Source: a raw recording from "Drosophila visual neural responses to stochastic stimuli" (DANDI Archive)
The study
The authors image neurons of the motion-detection circuit in the optic lobe of living fruit flies by two-photon microscopy during visual stimulation. They alter ion channel expression in single cell types to ask how the timing of excitatory and inhibitory inputs sets the speed tuning of motion detection. T4 (light edges) and T5 (dark edges) are direction-selective; the amacrine cell CT1 is one inhibitory input to T4.

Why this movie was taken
It is one of many recordings collected to compare T4/T5 responses between manipulated and control flies; it was not chosen for what it shows. In this female, CT1 output is blocked by tetanus toxin (T4T5_GC6f_CT1_TNT). T4 and T5 express GCaMP6f, brighter when calcium rises (930 nm excitation). Left: fluorescence, fixed contrast. Right: dF/F against each pixel's 25th percentile in the clip, -45.2% (black) to +436.7% (white), dim pixels damped. The clip is 0 to 59.69 s, 195 frames about 0.31 s apart, each averaging 4 raw frames (780 of 12762), so faster changes are blurred. The 13 Hz rate is taken from metadata; another header says 3 Hz. Stimulus content and times and the scale are not stored. Prior motion correction can leave black margins and jumps; stripes or uniform flicker are probably stray stimulus light. 1 px smoothing; no bleaching correction; the view may be rotated or mirrored.

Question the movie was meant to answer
How does calcium in T4 and T5 cells behave over time and across the field during a visual-stimulus session when CT1 output is blocked?

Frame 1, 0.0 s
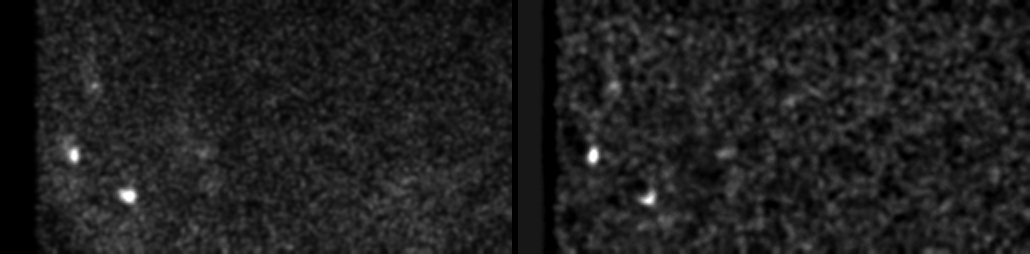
T4 and T5 cells are resting across the imaged tissue. From other work, T4 dendrites in the medulla compare excitation from Mi1 and Tm3 with offset inhibition from Mi4, C3 and CT1. T5 does the equivalent for dark edges in the lobula, where CT1 is the only known input on the null side (PMC7069908), and both send axons to the lobula plate, sorted into layers by preferred direction. Each cell sees only a small patch of visual space, so a moving edge should recruit the cells along its path in sequence. Here tetanus toxin in CT1 cleaves synaptobrevin and stops its vesicle release, which probably removes one of several inhibitory inputs to T4 but most of the offset inhibition to T5. The test is whether responses then become larger, longer or less selective.

Two compact sites near the edge of the imaged tissue are intensely fluorescent. Their dF/F is bright on one side with a dark rim on the other, which is what a slightly displaced bright structure gives, so it is weak evidence of a calcium rise. Their small size suggests dense GCaMP6f in single terminals or neurites, though the compartment cannot be identified. Elsewhere GCaMP6f signal barely exceeds noise.

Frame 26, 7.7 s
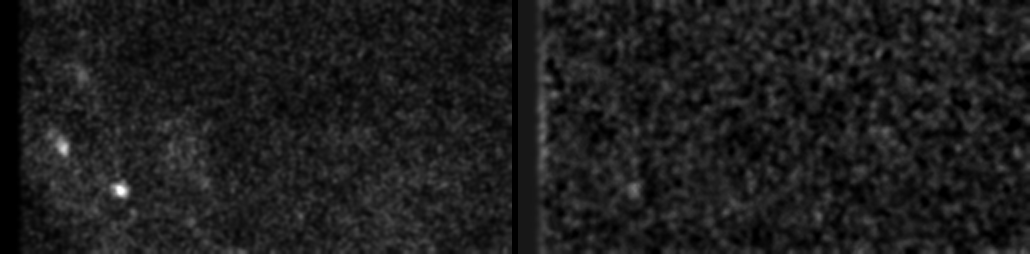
T4 and T5 cells stay near resting calcium through these eight seconds, with no wave of recruitment and no sustained response anywhere in the imaged tissue. The two compact sites remain the brightest GCaMP6f structures throughout, yet their dF/F falls to near background by 1.2 s and stays low, so their brightness is a standing property. They probably hold dense GCaMP6f or chronically raised calcium, for example in a packed neurite, a cell body or an unhealthy cell; dF/F cannot separate these.

The faint rise at the lower site at 7.7 s is too small to call activity. With CT1 output blocked, the remaining inhibition and weak resting drive are probably enough to keep these cells quiet. Absent stimulation would look the same, and the field's faint background, which probably includes stray stimulus light, shows no upward step in these seconds, so an edge may simply not have reached the cells.

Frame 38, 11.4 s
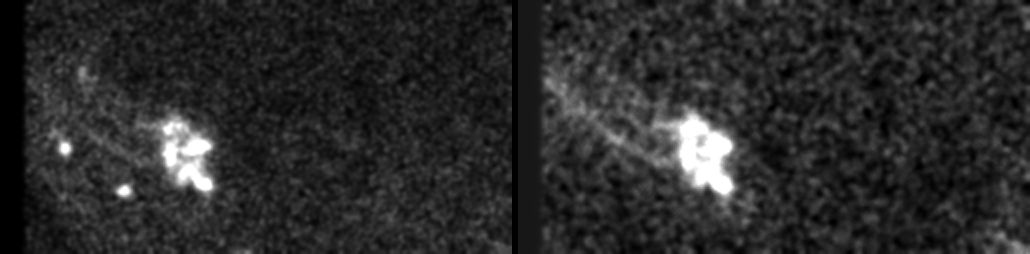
T4/T5 cells now respond, weakly at first and then in a fast sweep that ends this interval in a strong, local calcium transient. Around 9.2 to 10.2 s the band of processes along the tissue edge and a faint patch inward of it brighten together by about half, then sink back. At 10.8 s a branched site beyond the upper punctum nearly doubles; at 11.1 s activity fills the strip between it and the patch; by 11.4 s the patch is a knot of swollen lobes at more than four times baseline. Tissue shift cannot explain this order; the paired bright and dark rims at the puncta around 10.2 s are shift.

Thin neurites leading from the knot toward the edge also brighten, so calcium rises along connected processes. The lobes suggest axon terminals in the lobula plate, where depolarization would open voltage-gated calcium channels.

Branch, strip and knot in turn fit an edge crossing the fields of neighbouring cells. A faint background, equal in dim and bright areas, also rises from about 8.5 s, as stray light from a brightening stimulus would. Response size cannot be attributed to CT1 block from this fly alone.

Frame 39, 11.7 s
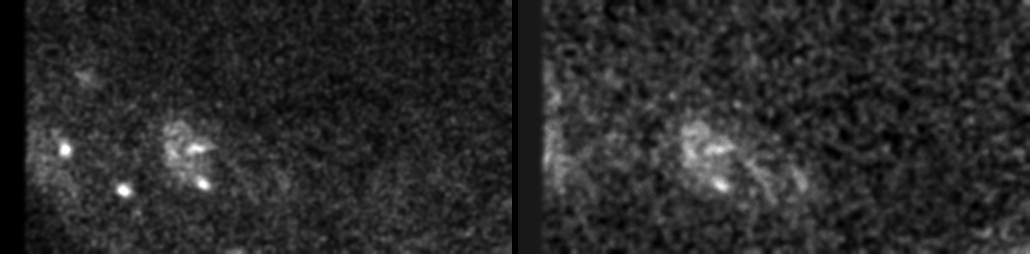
The active T4/T5 processes are already returning toward rest, so the response was a brief calcium transient. Most lobes of the knot fall from the top of the dF/F range to modest levels within one frame, about 0.31 s if the 13 Hz rate is right, and the neurites leading toward the tissue edge fade with them. The standing puncta keep their place and brightness, which argues against a focus shift. Calcium entry has probably stopped, leaving pumps and buffers to clear the ion; two small spots stay brighter, perhaps from larger entry or slower clearance.

A thin, branched process beyond the knot, away from the edge, now brightens faintly, as does a diffuse patch at the edge. Inward recruitment would suit a moving stimulus, but the simultaneous edge signal does not fit a simple one-way sweep. The quick fall suggests that CT1 block has not left this response prolonged, although no control is shown.

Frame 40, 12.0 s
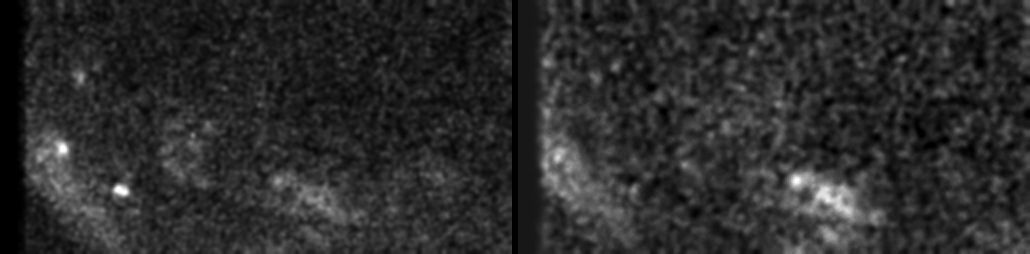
The response passes to a new set of T4/T5 processes while the first group returns to rest. The knot is now only faintly above background, and the nearer of the two thin branches beyond it has faded too. The farther branch gives way to a strong calcium rise: a compact hot spot where it lay, continuing into a lobed, elongated patch still farther from the edge. The standing puncta move only slightly, so tissue shift cannot explain this.

Knot, branches and patch thus peak in sequence, as expected if a moving edge crosses the visual fields of neighbouring cells whose processes form a retinotopic map. That strengthens the case for a stimulus-driven sweep, though the stimulus is not recorded.

A curved band along the tissue edge also brightens more broadly, so at least two regions are active together. They may be different layers or compartments, or patches of the map reached by different parts of the pattern. With CT1 blocked, activation here remains local and sequential.

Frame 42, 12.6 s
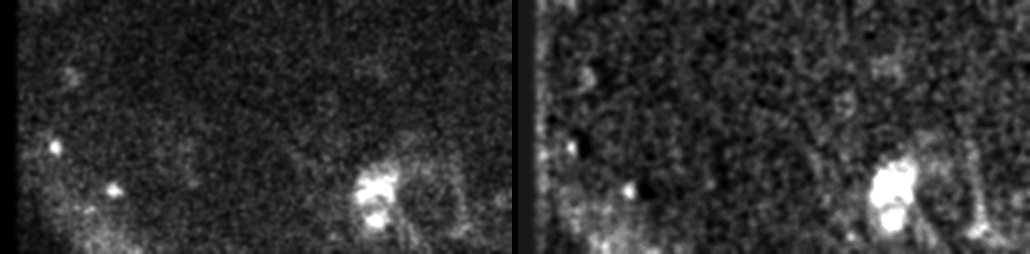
The sweep of T4/T5 activity moves on, away from the tissue edge, and reaches a second site of strong, local response. The elongated patch weakens as calcium rises in finer processes just beyond it at 12.3 s. By 12.6 s both are near rest, while a lobed knot at their far end reaches the top of the dF/F range. The standing puncta shift slightly the opposite way, so displacement cannot explain this.

Activity in the edge band also progresses: its upper part fades while a lower part stays raised. Parallel progress in two regions strengthens the case for one moving stimulus crossing two retinotopic arrays, probably different neuropils or layers.

A thin process beyond the knot brightens faintly at 12.3 s, before the knot peaks, so it is either another compartment of the same cells or an exception to strict order. The two knots far outshine the sites between them, perhaps through better-matched tuning, more GCaMP6f or better focus. Despite CT1 block, each site's response remains brief.

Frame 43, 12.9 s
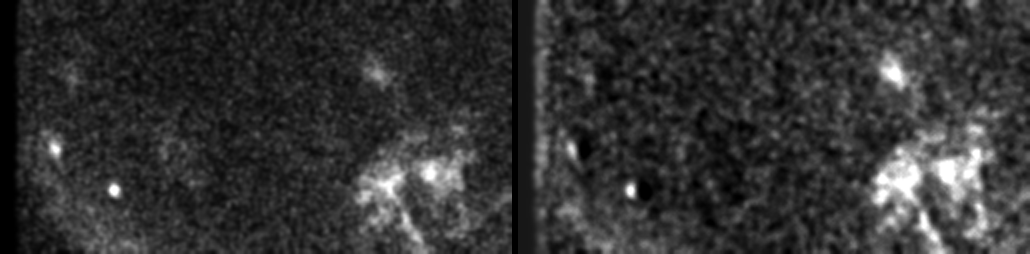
The sweep continues past the second knot: T4/T5 activity spreads on to neighbouring processes farther from the tissue edge. The knot's lobes drop from the top of the dF/F range to a patchy, intermediate level, while a new cluster beside them rises strongly. The thin process beyond, only faint before, now carries bright, bead-like swellings, so its early rise was probably the start of its own response.

A forked neurite and stalk below the knot also brighten as the lobes fade. This could be calcium in the axon of the same cells, or a neighbouring cell recruited slightly later.

A separate compact site, well away from this group, rises from faint to strong, so recruitment is not a single front. It may belong to another layer or compartment. The edge band meanwhile sinks toward rest. Even with CT1 blocked, activity moves on within fractions of a second.

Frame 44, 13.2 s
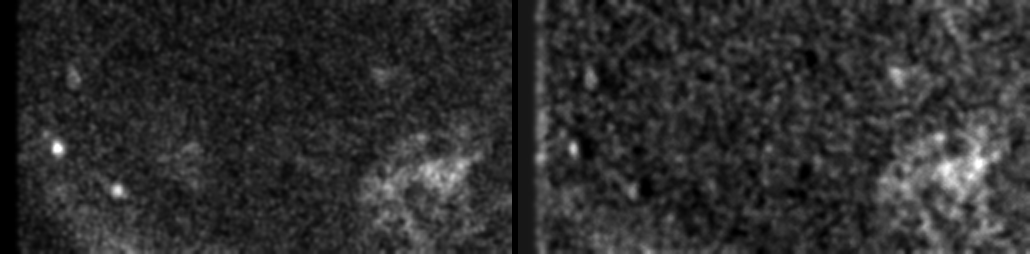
The T4/T5 cells are now mostly returning toward rest, with the earlier-recruited processes furthest along. The second knot's lobes sink to a weak, diffuse level, while the neighbouring cluster keeps about three quarters of its peak and the bead-like swellings beyond it also fall less, so these remain the most active sites. That staggered decline fits processes driven one after another. No strong new site appears farther out, so the sweep has either ended here or is leaving the imaged tissue.

The forked neurite and stalk, bright only at 12.9 s, fade almost completely, and the separate compact site drops to about half. Calcium clearance is probably outpacing entry in all of them; GCaMP6f itself takes a few tenths of a second to dim, so calcium may be falling faster than this.

The standing puncta shift slightly and change a little in brightness, so a small focus change may contribute, but it would not readily explain so uneven a loss. Without CT1 output, the earlier-recruited cells still end their responses quickly; the last ones have yet to do so.

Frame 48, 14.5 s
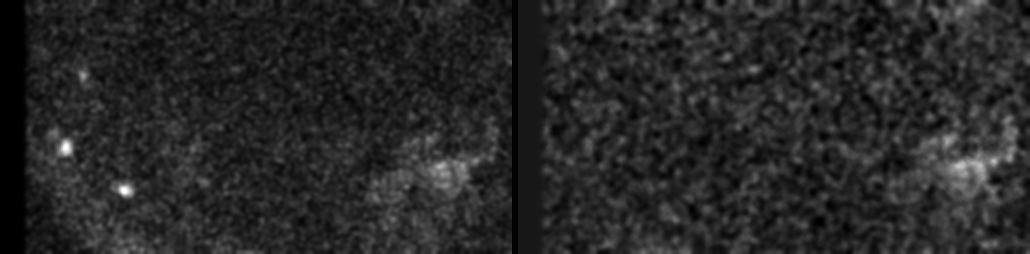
The last-recruited T4/T5 processes do not return straight to rest: calcium falls at first, then holds in a local tail at about half its peak. Most of the drop comes by 13.5 s, when the separate compact site is lost in noise and the second knot's region turns faint. The neighbouring cluster then barely declines through 14.5 s, where its GCaMP6f signal is still more than twice the resting level.

The tail outlasts the few tenths of a second GCaMP6f usually needs to dim, so some calcium is probably still entering or being cleared slowly. A fall that stops at a plateau favours continuing entry. Continuing excitation would do this; reduced inhibition from the CT1 block might too, but there is no control. The field-wide stray light adds only a small part, since the rise is confined to this cluster.

A thin process running outward from the cluster also stays active, with a brighter tip at 13.8 s and a faint curved extension at 14.5 s. That hints at weak late recruitment, but its shape changes as the tissue shifts, so a renewed sweep is not established.

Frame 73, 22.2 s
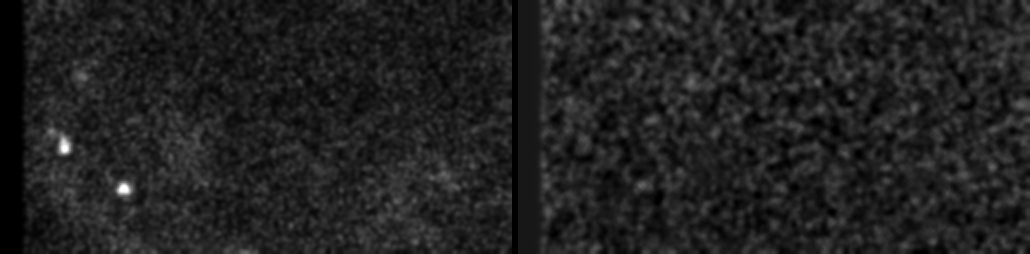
The last-recruited T4/T5 cluster finishes returning to rest, and it does so over seconds. Its dF/F is still clearly raised but more diffuse at 15.7 s, weaker at 16.9 s, barely visible at 18.5 s and lost in noise by 19.7 s. The outward process that hinted at late recruitment fades by 15.7 s without passing activity on, so a renewed sweep now looks unlikely.

A decline this long far outlasts GCaMP6f's own dimming, so calcium was probably still entering weakly, or being cleared slowly. The earlier sites dimmed in well under a second, so the tail is local. CT1 block should affect every column, so it would not by itself explain a tail at one place. An edge that stopped or lingered in these cells' visual field would fit, but the stimulus is unknown.

From 19.7 to 22.2 s the cells stay quiet. Losing CT1 output has not left lasting activity here.

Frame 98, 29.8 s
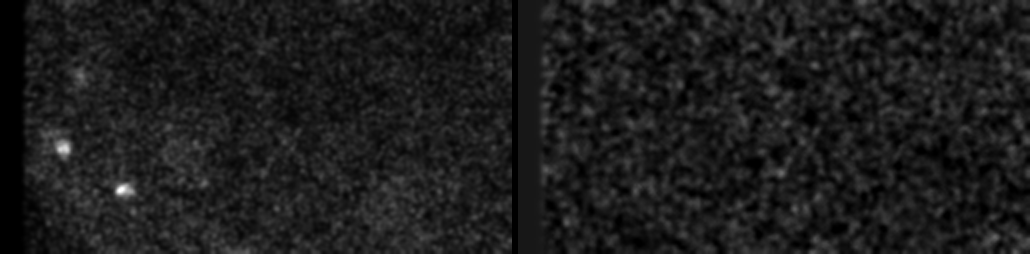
T4/T5 cells respond a second time, about 12 s after the first sweep began, and again in sequence away from the tissue edge. At 23.1 s two spots beyond the upper punctum brighten; by 23.7 s a strip runs from there to the site of the first bout's first knot. At 24.0 s a haze lies farther inward while the edge band rises briefly; by 24.3 s the site of the second knot is active, and by 25.2 s its neighbouring cluster. The puncta's own dF/F, flanked by dark rims, is tissue shift; the sweep is too long for that.

This is largely the first bout's route, as expected if an edge crosses the same retinotopic map in the same direction. The faint field-wide light that rose before the first bout falls across this one, so the first may have been a light edge, favouring T4, and this a dark edge, favouring T5; the stimulus itself is unknown. The responses are several times weaker.

The cluster that recovered over seconds before now returns to rest within about 0.6 s, so that tail was not a fixed property of these cells or of CT1 block. The cells then stay quiet to 29.8 s.

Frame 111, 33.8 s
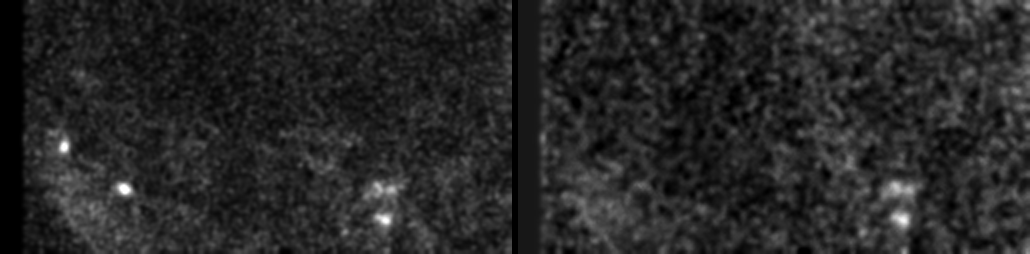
T4/T5 cells begin a third bout about 10 s after the second, after staying near rest through 32.6 s. By 33.2 s the tissue edge below the standing puncta brightens, and a faint streak rises across the field. By 33.8 s two strong, compact responses appear beside that streak, at the site of the first bout's second knot, while weaker activity spreads through processes nearer the edge. The puncta barely move, so tissue shift cannot explain this.

The edge activity extends upward along the tissue between these two moments, whereas in the first bout it faded from the top. That would fit motion in another direction, but two moments are thin evidence. Three control flies in this dataset respond within the same seconds of the recording for all three bouts, which makes a shared, repeated stimulus far likelier than spontaneous activity.

The haze over the whole field is probably stray stimulus light, which rises again now; the compact sites are too local for that. Even with CT1 blocked, the cells go from rest to strong calcium in about 0.6 s, and only in a few places.

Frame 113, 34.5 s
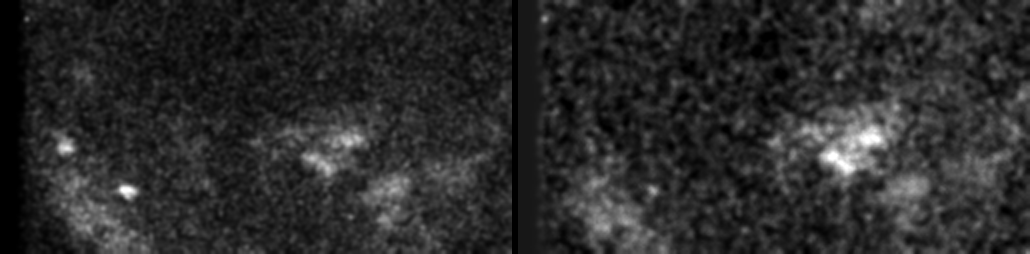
The third bout passes to other T4/T5 processes within fractions of a second. The two compact sites fade into the background by 34.2 s, while a mottled patch farther inward rises, along with a rounded patch and two thin neurites converging below it. By 34.5 s two lobes within and beside the mottled patch reach the top of the dF/F range, the neurites are lost, and a diffuse, moderate rise appears near the first sites.

This handover would fit a moving stimulus driving neighbouring cells in turn, but the return of activity near the first sites argues against a single clean front. The first sites vanish unusually fast for GCaMP6f, and the upper standing punctum later dims and broadens, so a focus shift may contribute.

The edge band sinks by 34.2 s and returns more strongly by 34.5 s, mainly in its lower part, which weakens my earlier reading of a steady upward spread. With CT1 blocked, activity is broader here but still patchy.

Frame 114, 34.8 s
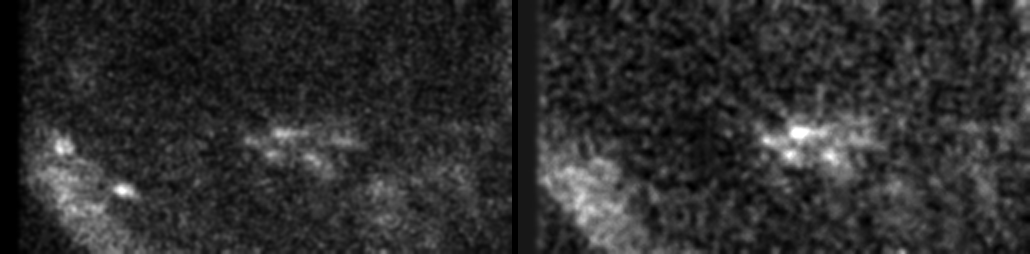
The third bout now moves in one direction: T4/T5 activity passes from the two lobes to neighbouring processes nearer the tissue edge. The far lobe drops from the top of the dF/F range to a faint streak, the near one shrinks to a spot, and two compact sites on its edge-facing side rise strongly. The standing puncta shift only slightly, much less than this step. The diffuse rise near the bout's first sites also fades, so it was not the start of a return.

The edge band strengthens and now fills upward to the upper punctum, partly restoring my reading of an upward spread. In the first bout, activity swept away from the edge and the band faded from the top. Both regions now run roughly the other way, as expected if the stimulus moves oppositely and drives cells with different preferred directions, although the cells' tuning is unknown. With CT1 blocked, activity at the lobes still declines quickly as neighbours are recruited.

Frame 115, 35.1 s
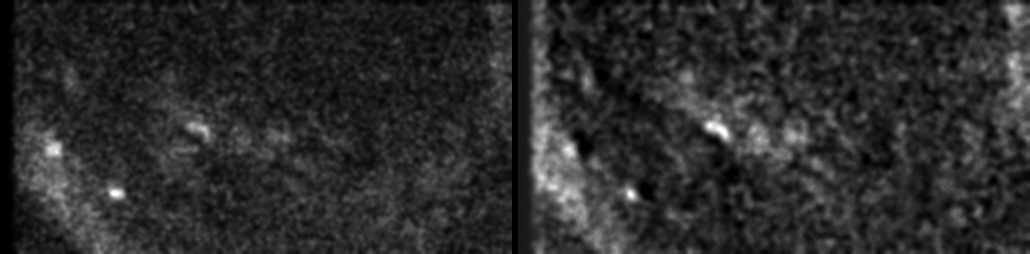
The third bout's sweep continues toward the tissue edge: T4/T5 activity leaves the cluster and recruits a short, curved process well beyond its edge-facing side. That process was at background at 34.8 s and now tops the dF/F range, with a faint haze around and beyond it. The standing puncta also shift toward the edge, with paired bright and dark rims in dF/F, but only by a small fraction of this step, so displacement cannot explain the recruitment.

The cluster's brightest sites fall to two weak, rounded patches, and its trailing sites nearly vanish. Calcium entry there has probably largely stopped as excitation passes to cells viewing the next part of the scene. A second step in the same direction strengthens the reading that this bout runs opposite to the first.

In the edge band, the lower part weakens while the part near the upper punctum stays raised, consistent with an upward sweep, although the shift makes its outer margin unreliable. With CT1 blocked, activity remains local and moves on quickly.

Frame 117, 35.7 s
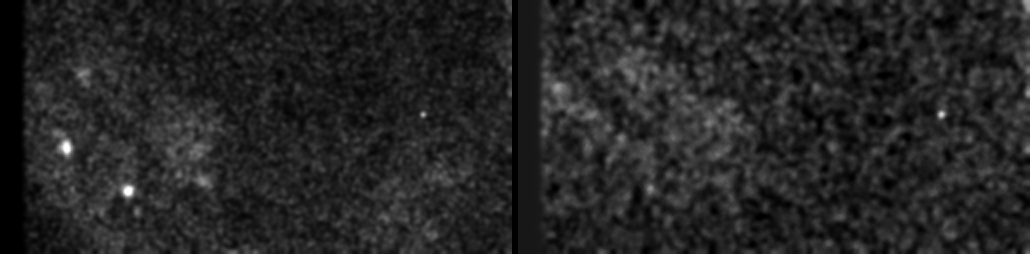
The third bout's sweep runs on almost to the tissue edge and then fades. At 35.4 s calcium stays high in the curved process and spreads into a long streak of T4/T5 processes on its edge-facing side, while the two trailing patches sink into noise. The puncta hardly move during this step, so it supports a continuing sweep; the streak could be the axon or dendrite of the same cells, or neighbours recruited next. The edge band fades at the same time, leaving only a faint trace.

By 35.7 s a diffuse haze replaces the streak and reaches the branched site beyond the upper punctum, where the first bout's sweep began. The tissue also moved back and the puncta sharpened, so the speed of the streak's fall is unreliable.

This sweep passes mainly through processes beside, not on, those of the first: the middle cluster that tops the range here was nearly silent then, and the first bout's elongated middle patch stays weak now. That fits neighbouring layers with opposite preferred directions, still separated despite CT1 block, although the cells' tuning is unknown. The lone pinpoint across the field is probably detector noise.

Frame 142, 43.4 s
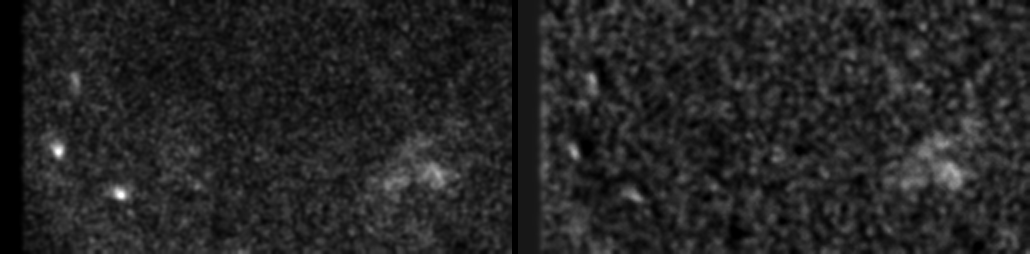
T4/T5 cells finish the third bout, mostly rest for several seconds, then respond a fourth time. The haze peaks over the branched site at 36.0 s and is gone by 36.9 s. The far cluster, which had the first bout's tail, stays weakly raised, about a third to a half above its resting level, from 36 s until the new response, and a thin process in the far corner brightens near 40.9 s. So a fainter sustained signal returns here while most cells are quiet.

From 41.5 s calcium climbs over about 1.3 s in a lobed patch at the second knot's site, then passes to the far cluster, with rounded, terminal-like lobes, by 43.4 s. The puncta shift the opposite way, so this advance is recruitment of neighbouring cells. It runs in the first bout's direction but more slowly, and the middle of the route stays silent.

The stray light does not step during this bout, and three control flies are largely quiet in the same seconds. It may therefore be activity released by CT1 block, or a response peculiar to this fly; one bout cannot decide. The edge band stays near rest.

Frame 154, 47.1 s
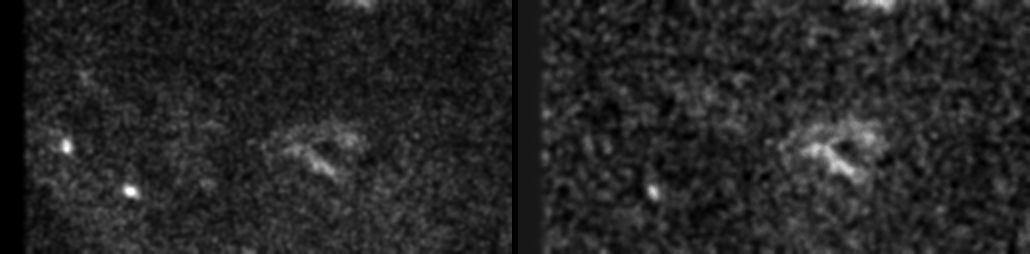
T4/T5 cells end the fourth bout and start new activity only about one to two seconds later. The far cluster stays raised in finer, branching processes at 44.0 s and by 44.6 s has fallen to the weak level it held before the bout, so it recovers quickly from the peak but not to full rest.

A compact site in the far corner then brightens at 45.8 s. A weak, diffuse rise near the old cluster follows at 46.5 s; by 46.8 s a patch nearer the standing puncta is active, and by 47.1 s it is a looped set of processes, probably several neurites around an unlabelled or inactive space. Another compact site lights at the upper margin at 46.8 and 47.1 s, as it did at 34.2 s. The puncta move far less than the distance between these sites.

The order is a sweep back toward the tissue edge, and the loop lies where the third bout's middle cluster did, so the same processes probably respond to the same direction. The stray light now begins to fall, so this may be the dark-edge counterpart. With CT1 blocked, activity remains patchy, and the edge band rises only weakly.

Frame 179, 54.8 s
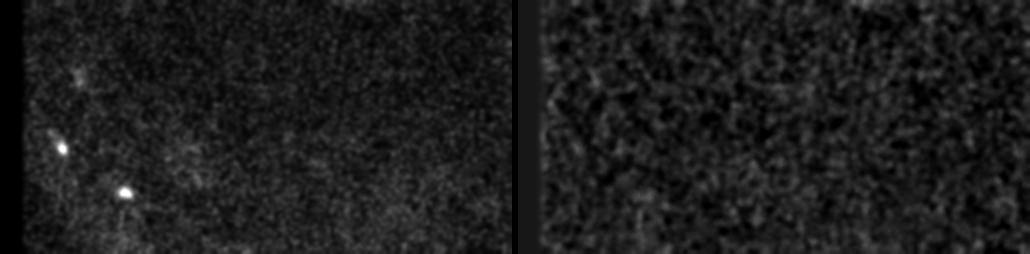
T4/T5 cells complete the sweep toward the tissue edge and then rest for about six seconds. The looped processes are back near baseline by 47.7 s, when the site of the first bout's first knot, nearer the edge, rises by about 40%; it is quiet again by 48.3 s. The far cluster loses its last weak signal by about 48 s as the stray light falls, so its sustained activity may depend on the brighter phase of the stimulus. No seconds-long tail follows.

A thin neurite appears faintly from 47.7 s and by 48.3 s runs between the lower standing punctum and the tissue margin, ending in a small bright spot; it is gone by 49.5 s. That could be a brief calcium rise along one process, or a neurite passing through focus; it suggests the punctum lies on a neurite.

The compact site at the upper margin brightens weakly at 52.3 and 53.5 s, when the tissue has shifted so that more of this margin enters view, so this dimmer reappearance need not be activity. The stray light stays low during the pause, so probably no effective edge reached these cells, though brief responses may be missed.

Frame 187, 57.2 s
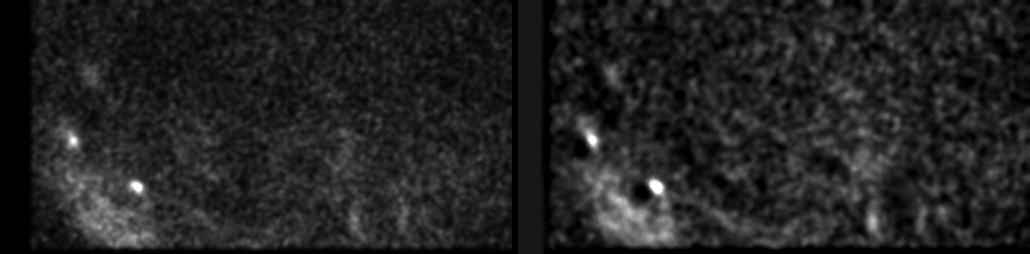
T4/T5 cells leave their long rest and begin a new bout, led this time by the edge band, which stayed largely quiet through the previous two. Calcium in the band rises faintly in its lower part at 56.0 s, before the tissue moves, then strengthens and fills upward toward the upper punctum by 57.2 s. The puncta's own bright dF/F and dark rims are displacement; the band is too broad for that and brightens in raw GCaMP6f fluorescence too, though the shift may alter its outline.

Across the field, a thin neurite near the lower margin flickers weakly from 55.1 s and is clearer by 56.9 s, when a roughly parallel neighbour joins it. Both regions are again active together, and the upward filling resembles the third bout, so a similar stimulus direction may have returned. The build-up takes about a second, slower than earlier onsets, perhaps because cells join one by one. CT1 block still leaves most of the field quiet.

